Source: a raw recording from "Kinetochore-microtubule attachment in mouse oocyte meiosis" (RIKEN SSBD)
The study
The authors ask how the attachment of chromosomes to spindle microtubules, through kinetochores, is regulated in time and space during meiosis I in mouse oocytes. They consider Aurora B/C kinases and the phosphatase PP2A, which works with different regulatory subunits.

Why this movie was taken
It is one of several recordings of oocytes expressing different PP2A regulatory subunits (B55, B56 or PR72), each fused to three mEGFPs. Here the subunit is B55, according to the folder name. Left: confocal fluorescence, a maximum projection of 17 planes 1.5 µm apart; green is the B55 fusion, magenta is H2B-mCherry (chromosomes). Right: transmitted light, middle plane only. There are 57 frames, about 15 min apart, from 0 to 839.2 min; the field is 30 µm (0.068 µm per pixel). No treatment is recorded, nor the stage at the first frame. Kinetochores and microtubules are not labelled. Projection removes depth; images are smoothed, with gamma 0.8 and contrast fixed for this movie alone, so weak green may be background. Bleaching is uncorrected. Whole-field jumps are probably microscope re-centring.

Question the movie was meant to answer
Where is the B55 fusion in the oocyte, relative to the chromosomes, and does this change over time?

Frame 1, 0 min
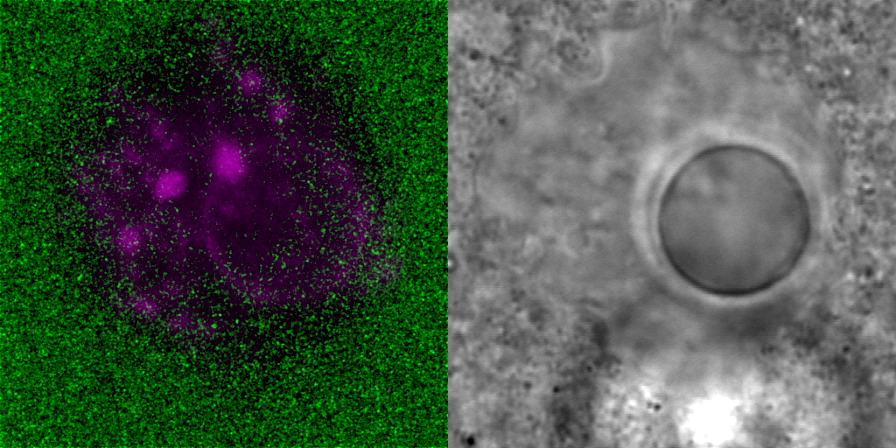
This mouse oocyte is still in prophase I, with its nucleus (the germinal vesicle) intact. Transmitted light shows a smooth nuclear area, free of cytoplasmic granules, holding one large round nucleolus about 10 µm wide. H2B-mCherry marks chromatin as scattered clumps, two of them bright, plus a faint haze through the nucleus and a weak arc along the nucleolus; the chromosomes have not yet condensed into separate bivalents.

On exit from prophase, Cdk1 activity normally breaks down the envelope, the bivalents condense, and a spindle assembles around them without centrioles. Kinetochores then capture microtubules over several hours. Aurora B/C phosphorylation loosens attachments and PP2A, best documented for its B56 form, opposes it (PMC7072534), with the regulatory subunit directing the phosphatase to particular places and substrates. The movie asks where B55 goes relative to the chromosomes.

For now the B55 fusion appears to be kept in the cytoplasm: its grainy signal fills the surroundings and drops sharply across the nuclear area, with no enrichment on chromatin. Antibody staining elsewhere put B55α mainly in the nucleus at this stage (PMC5432312). Three mEGFPs make the fusion probably too large to diffuse through nuclear pores, so exclusion need not reflect regulation or the native protein's position. Some of this weak signal may be autofluorescence or background, though uniform camera noise alone would not spare the nucleus.

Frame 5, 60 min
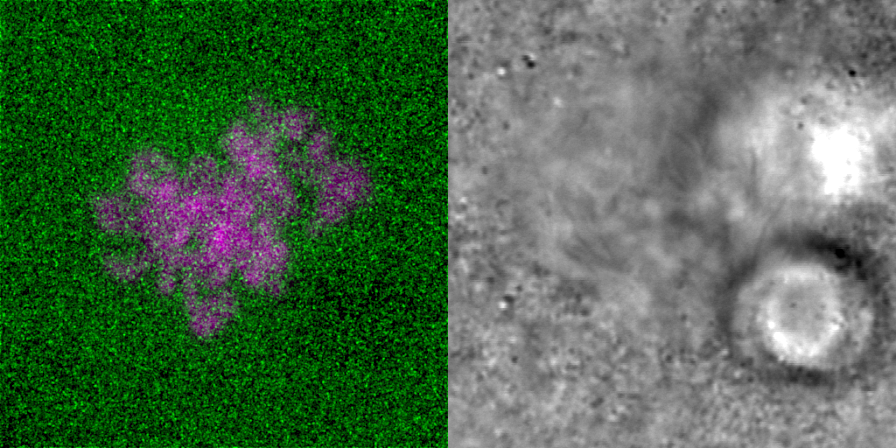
The oocyte has resumed meiosis. Between 45 and 60 min its germinal vesicle breaks down: at 45 min the nuclear boundary and nucleolus are still clear, but by 60 min both are gone and the boundary between clear nucleus and granular cytoplasm has blurred. The ring-like body now beside the chromosomes is probably an out-of-focus droplet already there at 45 min, not the nucleolus; it leaves a dim patch in the B55 signal. Cdk1 activation was probably already under way at 0 min.

Chromatin condenses first: the two bright clumps join by 15 min and thicker masses appear by 45 min. After breakdown the chromosomes gather into a lobed cluster about 18 µm across, possibly drawn in by early microtubules, which are unlabelled.

The B55 fusion stayed out of the nucleus until 45 min, then spread throughout its former space, fitting loss of the envelope barrier rather than targeted recruitment. Signal between and beside the chromosomes is now about 10–20% brighter than farther out, probably because this region is still poor in organelles and so holds more cytosol. That also argues that much of the signal is soluble fusion, since organelle autofluorescence would not fill a granule-poor space. Over the chromosomes themselves it is no stronger than farther out, and in projection some of it may come from cytoplasm above and below.

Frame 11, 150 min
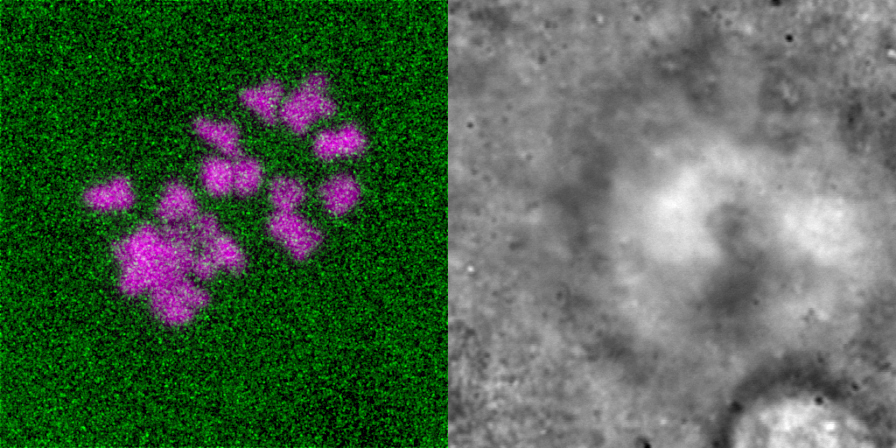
The oocyte is now in prometaphase I: condensation has turned the lobed chromatin mass into compact, separate bivalents. At 75 min the H2B-mCherry mass is still joined by irregular arms. By 90–105 min single bodies stand apart, some stretched into thin rods, and by 150 min most are short, dense and sharp-edged, fitting continued condensin-driven compaction.

The bivalents spread to about 22 µm across by 105–120 min, leaving gaps near the middle, then draw back to about 19 µm, with a dense group on one side. In other mouse oocytes, bivalents move outward over a growing microtubule ball and form a belt before aligning. This loose, open arrangement could be an early form, with the stretched rods perhaps under microtubule pulling, but projection alone could produce the gaps. No metaphase plate has formed.

B55 stays diffuse, with no visible rim or spots on the chromosomes. Its slight overall dimming may be bleaching. Any small kinetochore pool could be lost in this noise.

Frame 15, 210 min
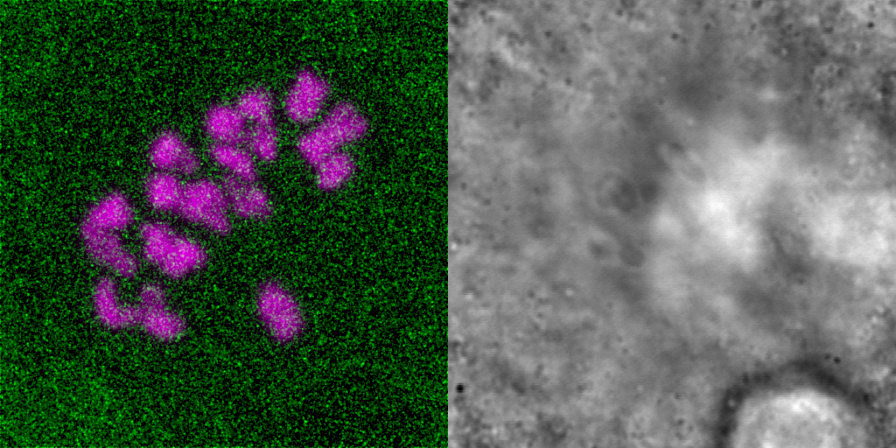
The bivalents are reorganising from a loose prometaphase cluster into an elongated band, probably as the spindle gains an axis. The dense group seen at 150 min loosens by 165–180 min. By 210 min most H2B-mCherry bodies lie in a slanted band about 22 µm long and 9–11 µm wide, which could be the prometaphase belt seen nearly edge-on. It is still too ragged for a metaphase plate.

One bivalent does not join. It drifts away from its neighbours between 165 and 195 min and stays several micrometres off the band at 210 min. Its kinetochores may be unattached or held mainly toward one pole, the kind of fault Aurora B/C activity is thought to help correct, but this movie cannot tell which. A ring about 4 µm across at 195 min, open by 210 min, may be a two-chiasma bivalent or overlapping neighbours.

B55 remains diffuse, without visible chromosomal or kinetochore-like spots, so nothing here suggests recruitment as bivalents reposition. Its displayed brightness falls by more than a quarter between 150 and 210 min, which may be bleaching, and by 210 min it falls further around the chromosomes than far from them, the first sign of a weaker zone.

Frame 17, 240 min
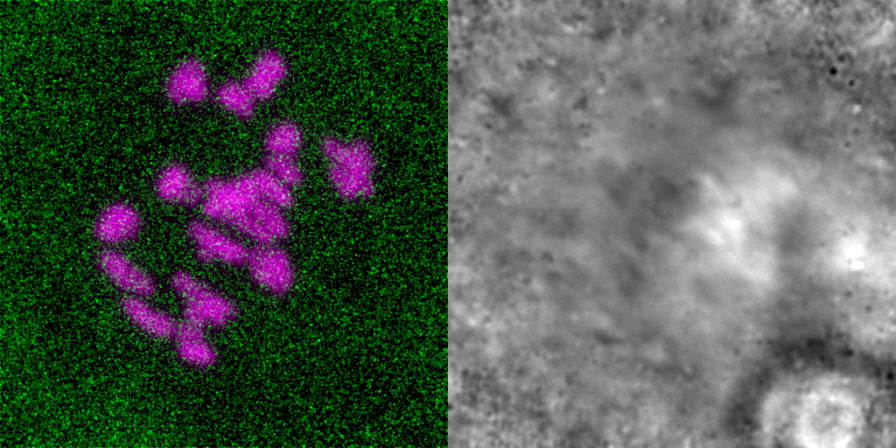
The bivalents are still in prometaphase and still trading places, so the band at 210 min was a passing arrangement, not a steady step toward a plate. The stray bivalent moves closer by 225 min. By 240 min a body of similar shape and tilt lies against the central group, probably the same one rejoining, perhaps after its kinetochores gained or corrected attachments.

Meanwhile, three H2B-mCherry bodies separate from the rest at one end, and an irregular body, possibly two overlapping bivalents, lies out to one side.

Several bivalents are now rods lying nearly parallel, roughly across the length of the earlier band. This suggests their kinetochores are being pulled along a shared spindle axis, an early sign of bi-orientation, though no spindle marker confirms it.

B55 stays diffuse, without chromosomal rims or paired kinetochore-like spots. Its slightly weaker signal around the chromosomes than farther out could reflect partial exclusion by the spindle or uneven background.

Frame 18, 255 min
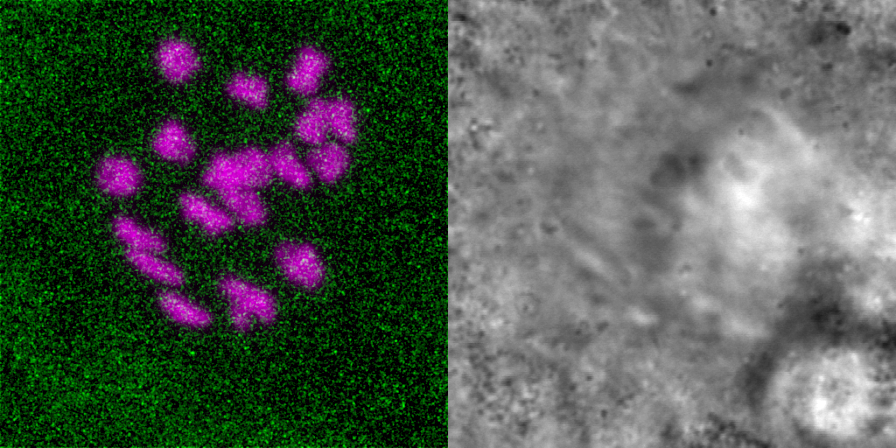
Prometaphase bivalents are still exchanging places, and they now form a more open, evenly spaced array. Allowing for a field shift, those that had separated at one end draw 1–2 µm back toward the rest, while two near the opposite end move outward by about 3 µm and the central group loosens. The array's length shrinks from about 21 to 19 µm. Bivalents now surround much of the centre, which fits a belt around a microtubule mass seen partly end-on, although several remain inside and the projection hides their depth.

The irregular side body now shows two lobes, strengthening the idea that it was two overlapping bivalents. Roughly 18 bodies can be distinguished, close to the 20 bivalents expected in mouse.

The rods along one side keep their shared tilt, probably reflecting persistent tension along one axis. No plate has formed. B55 stays diffuse without chromosomal enrichment, still slightly weaker around the bivalents.

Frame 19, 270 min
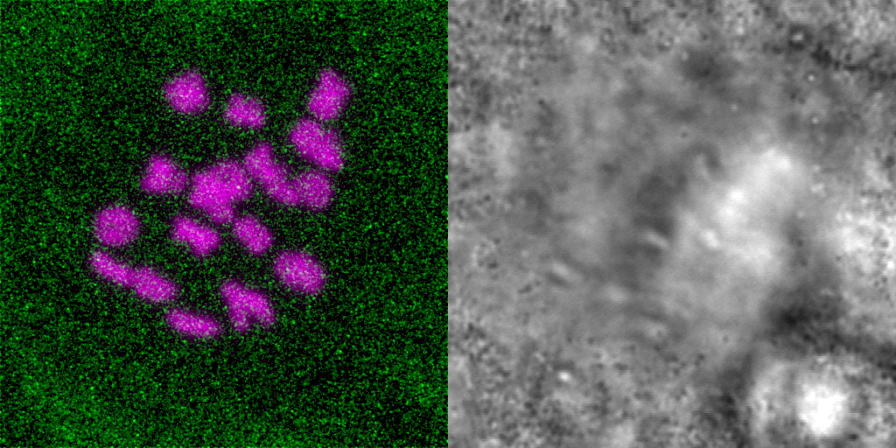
The bivalents remain in prometaphase, and the array tightens slightly while neighbours keep changing places. After allowing for a whole-field shift, those at its two ends move toward each other by roughly 1 µm and its length falls from about 19 to 18 µm, though its longest diagonal stays near 21 µm. This is a small step, and tilting in depth could contribute.

Movement is uneven. One rounded bivalent moves nearly 2 µm toward the rods along the side, where two that lay flank to flank now sit almost end to end. One bivalent separates from the central group, and beside that group a longer body appears, either a stretched bivalent or two overlapping ones. Such independent moves fit kinetochores still gaining, losing or shifting microtubule attachments.

Many elongated bivalents, now including several inside the array, share a similar tilt, supporting a common pulling axis, though not every bivalent follows it. No plate has formed. B55 shows no chromosomal rims or paired spots, so these rearrangements occur without detectable recruitment. Its weaker zone is now a distinct broad area around the array, where displayed signal is about two thirds of that 7–9 µm away. The fusion or autofluorescent organelles could be kept out of a growing spindle region; the movie does not separate these.

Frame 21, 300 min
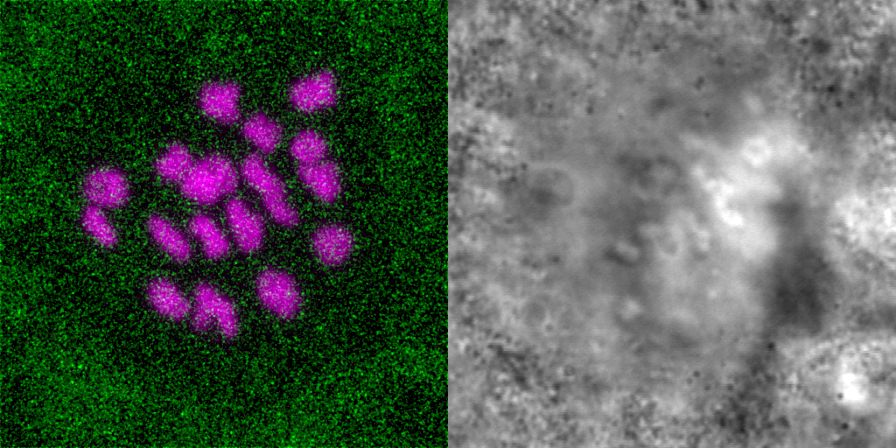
The chromosome array now turns as a unit, probably because the spindle carrying it is rotating. Bivalents on every side shift the same way around the centre, by roughly 15–20° over the two intervals, and the rods tilt with them. The large droplet does not circle with the array, so rotation of the whole oocyte is less likely, although a roll in depth cannot be excluded.

Kinetochore-driven rearrangement continues on top of this. Two rods that lay end to end separate by about 1.5 µm, and an overlapping pair on the opposite side resolves into two bodies. A narrow extension from the central group toward a neighbour at 285 min is gone by 300 min. Three neighbouring rods now lie nearly parallel, strengthening the case for bipolar tension. The array stays about 18 µm across, so this is still prometaphase without a plate.

B55 remains diffuse and weaker around the bivalents, with no chromosomal or kinetochore-like enrichment.

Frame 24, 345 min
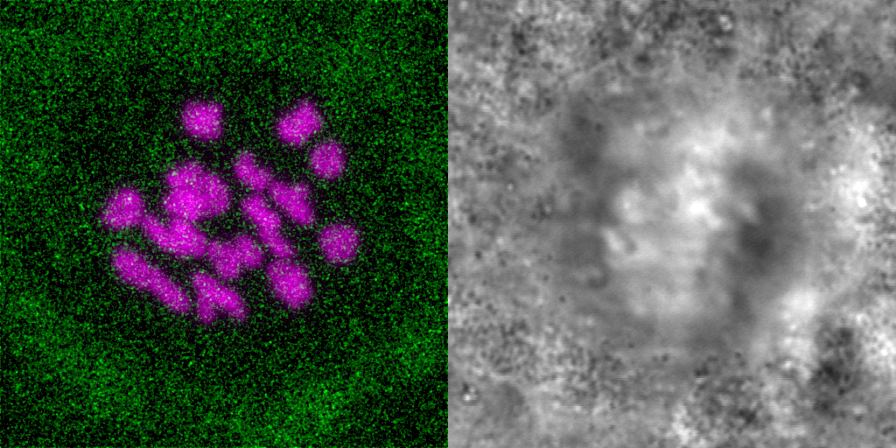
The bivalents are drawing closer as prometaphase continues, but not yet into a plate. The array stays about 17–18 µm along one axis while shrinking from about 18 to 15 µm along the other, mostly between 330 and 345 min. That could be early congression or the array tipping in depth; the earlier rotation does not clearly continue.

Individual bivalents still move independently. The outlying rod at one side travels inward until it sits end to end with a neighbour. The parallel trio breaks up: two rods overlap, while the third becomes short and two-lobed, probably turning as its kinetochore attachments or viewing angle change. Most other rods keep their shared tilt, consistent with sustained tension.

B55's weaker zone around the chromosomes, about 22 µm wide, roughly matches a rounded, granule-free area in transmitted light, so uneven background is unlikely. Whether it shows B55 itself kept out of the spindle region is doubtful: two other oocytes with the same fusion lack such a zone at similar times after breakdown, while one expressing PR72 has one. The fusion may be dim here, leaving autofluorescence from organelles such as the mitochondria that lie around the spindle (PMC6959240). B55 shows no chromosomal or kinetochore-like enrichment.

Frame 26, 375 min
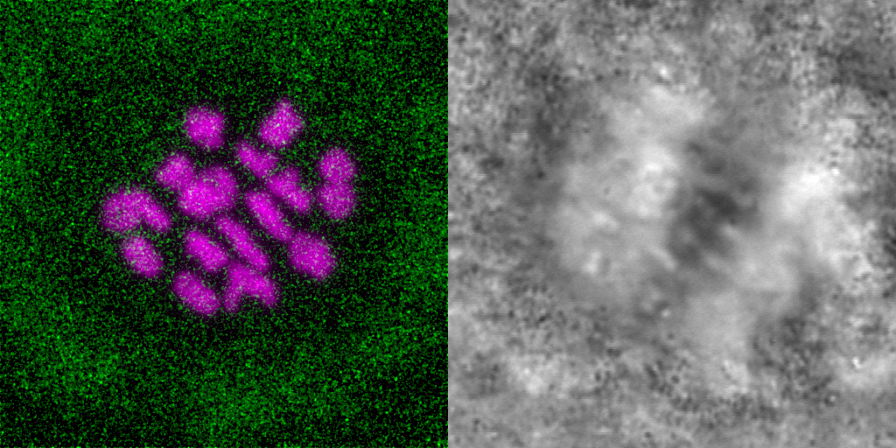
The bivalents are becoming more uniformly oriented, probably because more of them are now under tension along one bipolar spindle axis, but they have not formed a plate. Bivalents at one side crowd into an overlapping, ring-like group at 360 min, then resolve by 375 min into several distinct rods. Most rods inside the array now lie nearly parallel, while several outer bivalents remain rounded, perhaps end-on or less stretched. Transmitted light shows a dark, striped patch with matching tilt, probably the mid-plane bivalents, flanked by smoother areas that could be the two spindle halves.

Congression is uneven. One outer bivalent moves about 2–3 µm along the array's edge to touch its neighbour, mostly by 360 min, and another separates from the central cluster. Meanwhile the array stays about 17 by 15 µm, so the earlier narrowing did not continue.

B55 remains diffuse and weaker throughout the chromosome region, with no rims or paired spots, so this alignment proceeds without detectable B55 recruitment.

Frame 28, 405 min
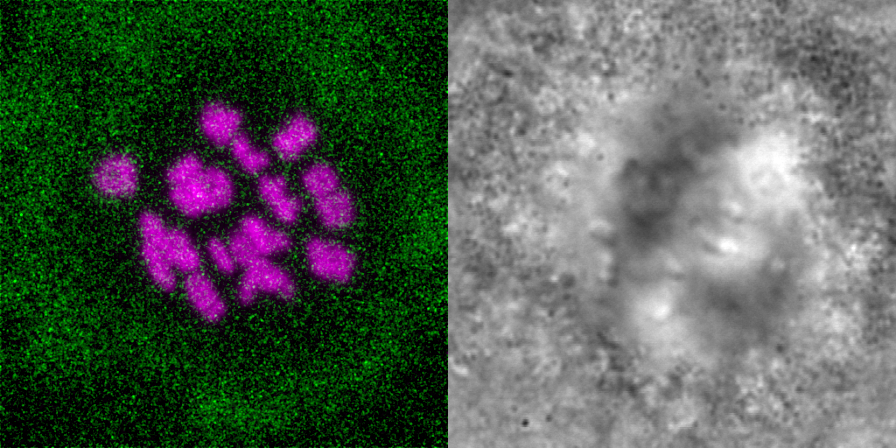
The bivalents are still exchanging places in prometaphase, and the ordered arrangement at 375 min has partly broken up. By 390 min the parallel rods inside the array have regrouped, with two nearly end to end; by 405 min several crowd into overlapping clumps, perhaps because attachments are being remade or because the array is tipping in depth.

One rounded bivalent at the array's edge still touches a rod at 390 min, then moves 1–1.5 µm outward, opening a gap of about 2 µm. Its kinetochores may be held mainly toward one pole, but projection cannot rule out a separation created by changing tilt. The array stays about 17–18 by 15 µm, so no edge-on plate has formed.

In transmitted light the dark patch has shifted and a second has appeared, so my reading of its flanks as two spindle halves now looks weak. B55 remains weaker around the chromosomes, with no enrichment even at the separated bivalent.

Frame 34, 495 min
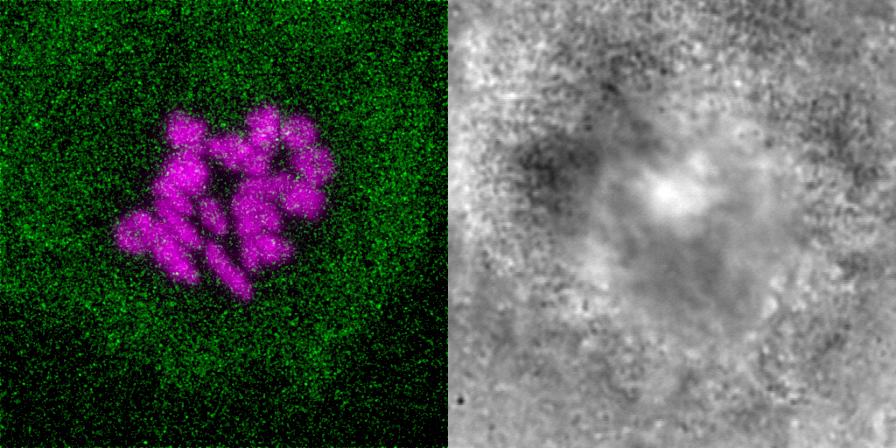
The bivalents are gathering into a tighter group, probably because more balanced pulling on their kinetochores is bringing them toward the spindle equator. The outlying bivalent rejoins first: its gap narrows to almost nothing by 420 min, and it stays against a neighbour from about 450 min onward. Any one-sided attachment it had may have been corrected, though closing in projection cannot prove this.

The array then shrinks gradually, from about 18 by 15 µm to 15 by 13 µm, the width falling most clearly between 465 and 480 min. Bivalents around its edge also circulate about 20° in one direction. The inner rods do not clearly turn with them, so spindle tilting may contribute. No edge-on plate is visible, but a plate seen obliquely is now possible, and projection cannot separate that from a compact prometaphase belt.

B55's weak zone contracts with the array, from about 22 to 15 µm wide, and deepens, with a brighter ring of cytoplasm closing in around it. Beyond the ring the signal falls again on one side, perhaps where the oocyte surface curves in and the cytoplasm is thinner. There are no rims or paired spots, so congression proceeds with no detectable B55 recruitment.

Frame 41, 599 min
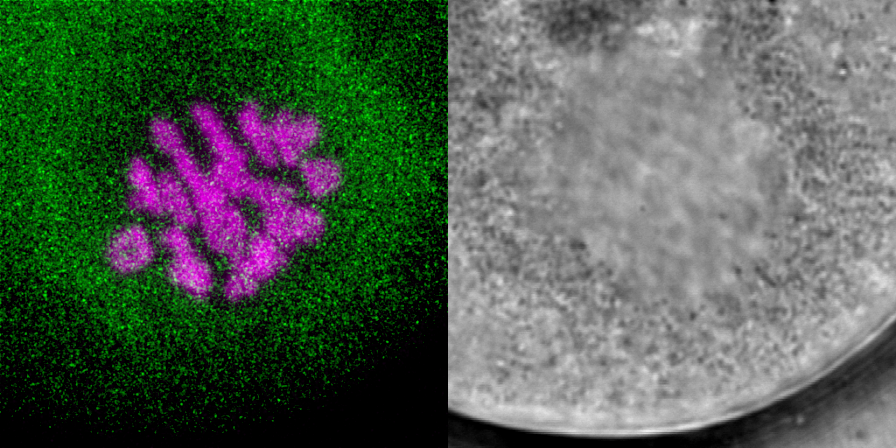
The bivalents are now probably aligned on a bipolar spindle, which swings into the viewing plane and then tilts back. They stay in an open array until 554 min; by 569 min they form a slanted band about 16 by 9 µm, counting the rods that project from it. Transmitted light then shows parallel fibres crossing the band's direction in a long, granule-free spindle, and rods at the band's edges point along them. By 584 min the band widens, and by 599 min the array is open again, about 16 by 13 µm, within a rounder clear area. So fast a reversal fits tilting better than plate disassembly. My "no edge-on plate" notes therefore did not exclude alignment before 569 min.

The cortex enters the field, consistent with spindle migration, although oocyte rolling remains possible. One bivalent now sits at the array's edge, perhaps misaligned.

The weak zone extends along the spindle at 569 min. Signal in the B55 channel over the bivalents nearly doubles between 554 and 569 min, then declines slightly as the array reopens, without paired spots. It never exceeds the signal beside them. That supports tilting: a spindle seen side-on has cytoplasm above and below it in the projection, whereas one seen nearly end-on fills the depth. Overlying cytoplasm is therefore likelier than binding.

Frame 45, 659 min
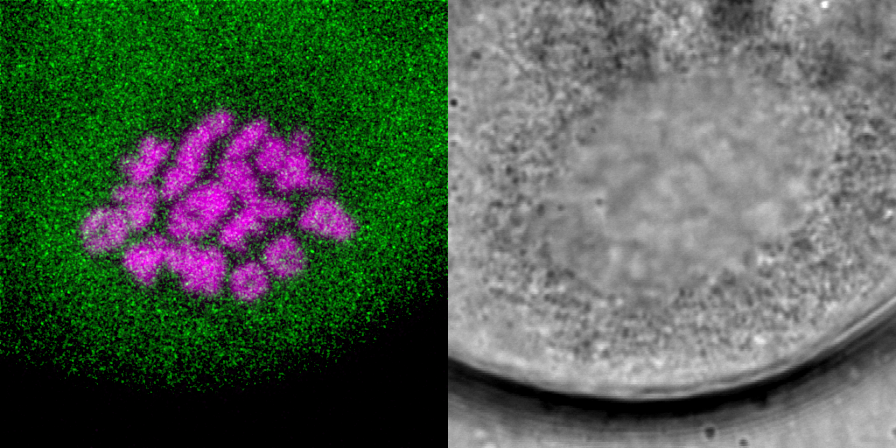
The whole chromosome array is turning as a unit, probably with its spindle. Inner rods swing through about 70°, in two bouts: some 35° by 614 min, a pause, then the rest by 659 min. Bivalents along one side circle the same way by about 50°, while the bivalent at the opposite edge lags. The granule-free area changes orientation too. The array ends about 3 µm nearer the cortex, which fits spindle migration, though oocyte rolling or focus could contribute.

The bivalents also spread parallel to the nearby cortex, from about 16 to 18.5 µm. Several outer ones look round with hollow centres, probably ring-shaped bivalents seen end-on, while inner rods stay long in the viewing plane. A fully aligned plate seen face-on should foreshorten most bivalents, so my reading of completed alignment is now less secure. No homologues separate, roughly 10 h after envelope breakdown.

B55 remains weakest over the inner bivalents, without paired spots. It is about a third stronger over the outer ones, although their H2B signal is just as bright. That fits their position nearer the rim of the weak zone, with more cytoplasm overlapping them, better than specific recruitment.

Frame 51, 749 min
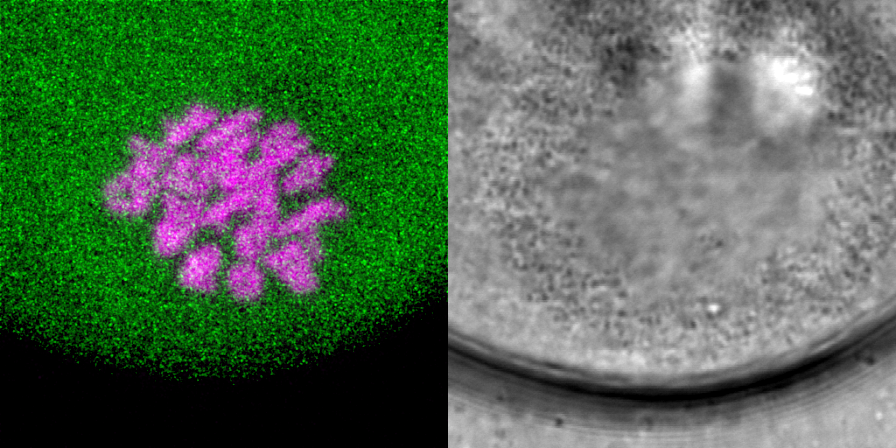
The bivalents are still joined and unsegregated roughly 11.5 h after envelope breakdown, while the spindle probably keeps changing tilt. The turn seen up to 659 min reverses: rods on the side away from the cortex swing back by about 25°, pointing nearly toward the cortex by 689 min, and remain mostly steep until 719 min. They then lean over again by about 40° by 749 min. Such rocking fits a spindle that is not firmly anchored. The array narrows along the cortex from 18.5 to 16.5 µm, mainly after 719 min, and comes no clearly closer to it, so migration has no further visible support.

Bivalents also move independently. Two round neighbours on the cortical side touch at 689–704 min, then one shifts roughly 2 µm inward. Inner bivalents overlap again by 749 min, perhaps through tilting. Continued repositioning could keep the spindle checkpoint active, though neither checkpoint nor attachments are labelled.

B55 brightens, over both the cytoplasm and the chromosomes, but forms no paired spots and stays slightly weaker over the bivalents than beside them. H2B-mCherry brightens modestly over the same interval. Better light collection at a changed depth could raise both, or both expressed proteins could be accumulating; recruitment to chromosomes would explain neither the cytoplasmic rise nor the H2B rise.

